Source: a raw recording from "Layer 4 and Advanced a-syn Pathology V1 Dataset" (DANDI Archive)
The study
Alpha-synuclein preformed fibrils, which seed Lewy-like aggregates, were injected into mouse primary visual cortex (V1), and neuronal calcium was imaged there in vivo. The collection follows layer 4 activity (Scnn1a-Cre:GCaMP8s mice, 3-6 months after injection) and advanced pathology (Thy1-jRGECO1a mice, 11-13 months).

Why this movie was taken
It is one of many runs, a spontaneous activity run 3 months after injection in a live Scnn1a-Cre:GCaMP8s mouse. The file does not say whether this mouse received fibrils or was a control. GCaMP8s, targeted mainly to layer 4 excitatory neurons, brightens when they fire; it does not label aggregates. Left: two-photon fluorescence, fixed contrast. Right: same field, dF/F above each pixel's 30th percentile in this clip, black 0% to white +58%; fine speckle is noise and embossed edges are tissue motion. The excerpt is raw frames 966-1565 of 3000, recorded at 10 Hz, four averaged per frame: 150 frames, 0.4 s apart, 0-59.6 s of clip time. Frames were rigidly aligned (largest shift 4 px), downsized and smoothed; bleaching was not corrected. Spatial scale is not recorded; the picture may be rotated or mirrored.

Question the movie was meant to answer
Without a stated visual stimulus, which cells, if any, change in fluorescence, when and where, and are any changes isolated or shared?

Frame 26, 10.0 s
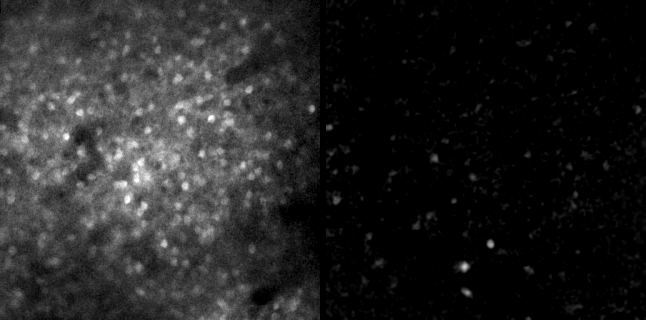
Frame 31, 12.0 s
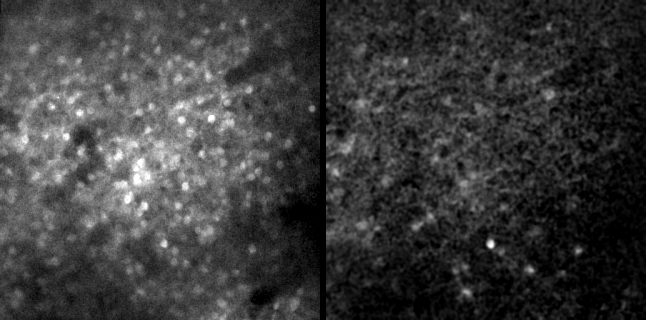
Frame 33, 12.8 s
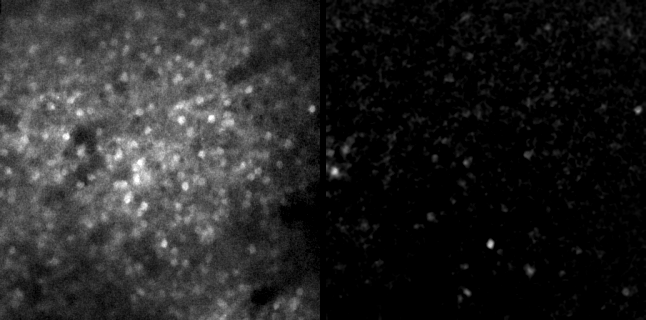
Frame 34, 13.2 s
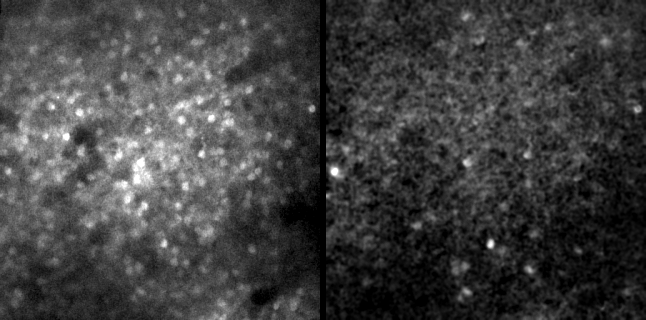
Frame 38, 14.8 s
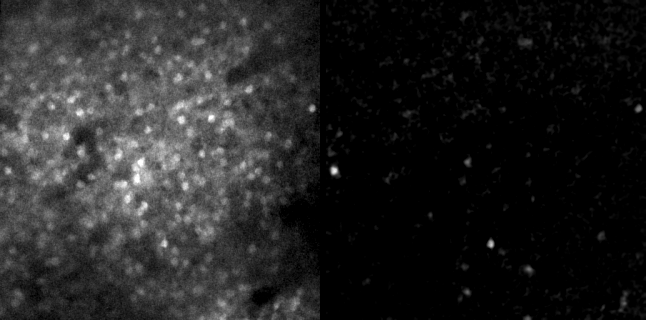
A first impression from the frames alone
Two kinds of shared event: neuropil-dominated and soma-dominated. Seen: neuropil is among its brightest at 27.6 and 28.8 s with only a few strong somata and many soma-sized dark spots. At 6.8 s, and at 49.2-50.8 s when neuropil is low, many more somata stand out. Neuropil height therefore does not predict how many cells appear recruited. Inference: rises like 27.6 s may reflect axonal, subthreshold dendritic or out-of-plane activity, while the others engage local spiking. Rivals: bright neuropil hides weak cells, and axial motion affected 26.8-28.4 s.

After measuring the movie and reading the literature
Bright background with few active cells during displacement
In this mouse's visual cortex more cells usually light up when the background glow rises; most exceptions came while the imaged tissue was shifted, so this clip does not show two separate kinds of event.

The proposal was that this recording holds two kinds of shared event, one of neuropil and one of cell bodies, and that neuropil height does not predict cell recruitment. What would settle the cause, a movement record, an inert reference or a second plane, is missing. The frames are described fairly; the generalisation fails.

I converted the left panel to approximate fluorescence, placed 303 cell-sized regions and counted those rising above local neuropil. Neuropil peaks at 27.6, 28.0 and 28.8 s with 13-17 active cells; at 6.8 s there are 39 cells with less neuropil. That contrast is real. Yet count rises with neuropil here (rho 0.70-0.87 by subtraction) and in 6 of 6 movies, also without displaced frames (0.64-0.86). This clip prefers one population to two; two other movies prefer two in the joint fit, but none does once displaced frames are removed. Neuropil is an incomplete predictor (cross-validated R2 0.21-0.56).

The second example, 49.2-50.8 s, is the tail of a burst at 48.4 s that had 38 cells and +18% neuropil: 25 of 26 cells active at 49.2 s were already active in the five preceding frames.

The first example coincides with tissue displacement, read from border padding. Of eight bright-neuropil, low-count frames, seven are displaced by at least 1 px; frame 3 is not. Displaced bright frames hold fewer cells than expected (p = 0.007; 0.008 with both main episodes dropped, seven frames left). Against a tight link, four displaced bright frames hold 20-28 cells, and none of four testable other movies is significant.

Could processing have made it? Partly. Each frame averages four raw frames after a shift of several pixels, so blur is expected. Blurring burst frames to match the contrast of quiet cells at 27.6 and 28.8 s leaves 27-34 cells, where 15-17 were seen; matching 28.0 s leaves about 18-25, where 13 were seen. Subtraction matters as well: with a coefficient of 0.7, frame 70 has 30 cells. The 60 s excerpt supplies very few episodes. Displacement alone did not raise neuropil in the equally shifted frames 74-75.

I infer, without testing it, a movement-associated neuropil rise plus optical loss of some cells. Axonal, dendritic and out-of-plane sources cannot be separated, and fibril status is unknown. The nearest opened paper, PMC5519560, already shows variable coupling between V1 neuropil and somata; PMC7318612 shows the axial-motion confound. What remains is one weak layer 4 example. No paper for this dataset was found.

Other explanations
1. Bright neuropil hides weak cells: minor for strong cells. Adding frame 18's 39 cell amplitudes recovered 32, 30, 28 at frames 70, 71, 73 against 34 and 32 at frames 46 and 66. At 60% amplitude detection is poor everywhere (15-20), so weak cells are missed in any frame.
2. Over-subtraction: partial. Coefficient 1.0 lowers frame 70 from 30 to 17. Quiet bright somata rose as much as surround (51.6/48.1 at frame 70) and the median fitted coefficient is 1.05, so about 1 is reasonable.
3. Motion blur, defocus or plane change as the main cause of few cells: about 25%. Blur alone can nearly halve a count (39 to 24 at 4 px; 39 to 25 at 1 px Gaussian), and contrast falls at frames 68, 71, 72 and 85. It falls short at 70 and 73. A move into a different plane was not simulated.
4. Laser or detector gain: under 3%. A 20% gain would raise soma-minus-surround contrast 20%; it rose 0-2%.
5. A separate axonal, subthreshold dendritic or out-of-plane state (first reader): not excluded for 26.8-28.8 s, but compartments cannot be separated and no two-cluster structure is seen in this clip. About 10%.
6. Fibril effect: untestable; injection status not recorded.

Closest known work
Nearest: PMC5519560 (opened in part). Mouse V1 layer 2/3, gratings, OGB/GCaMP6s: neuropil coherent over at least 200 um; soma-to-neuropil response ratio falls with contrast; light anaesthesia raises neuropil more than somata. Same: neuropil and somatic response can part within a shared signal. Left as new here: only a layer 4, GCaMP8s, spontaneous example tied to displacement. It cites Kerr et al. 2005 on axonal origin (not opened).
PMC7318612 (opened in part): axial shifts of microns during running change V1 fluorescence and alter apparent correlations with running. Same confound; boutons, with a vessel reference channel.
PMC5030095 (opened in part): locomotion responses in V1 layers 2/3 and 4; excitatory neurons largely unresponsive in darkness. Relevant only if displacement is locomotion.
PMC5955878 (opened in part): cells and neuropil both lower during absence seizures; different state.
PMC8643497 (opened in part): striatal fibrils, S1 layer 2/3, increased spontaneous activity and synchrony; no dissociation in passages read.

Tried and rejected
Two clusters: rejected in this clip; two of five others favour two in 2-D on all frames, none on undisplaced frames. Neuropil as a complete predictor: rejected; blocked cross-validated R2 0.21 now and 0.31 with lags at coefficient 1.0, 0.50 and 0.56 at 0.7; lags lower R2 in three of five others. Global template similarity as a motion flag: caught only frames 72, 83, 85. Blur as full explanation: insufficient at frames 70 and 73. Displacement as universal cause: rejected (16238894 displaced 41 v still 35 cells; frames 112, 113, 116, 119 here). Residual contamination as the whole correlation: pseudo-ROI counts do track neuropil (rho 0.19-0.56), but partial rho stays 0.63-0.81 in six movies; common light in active cells cannot be wholly excluded.

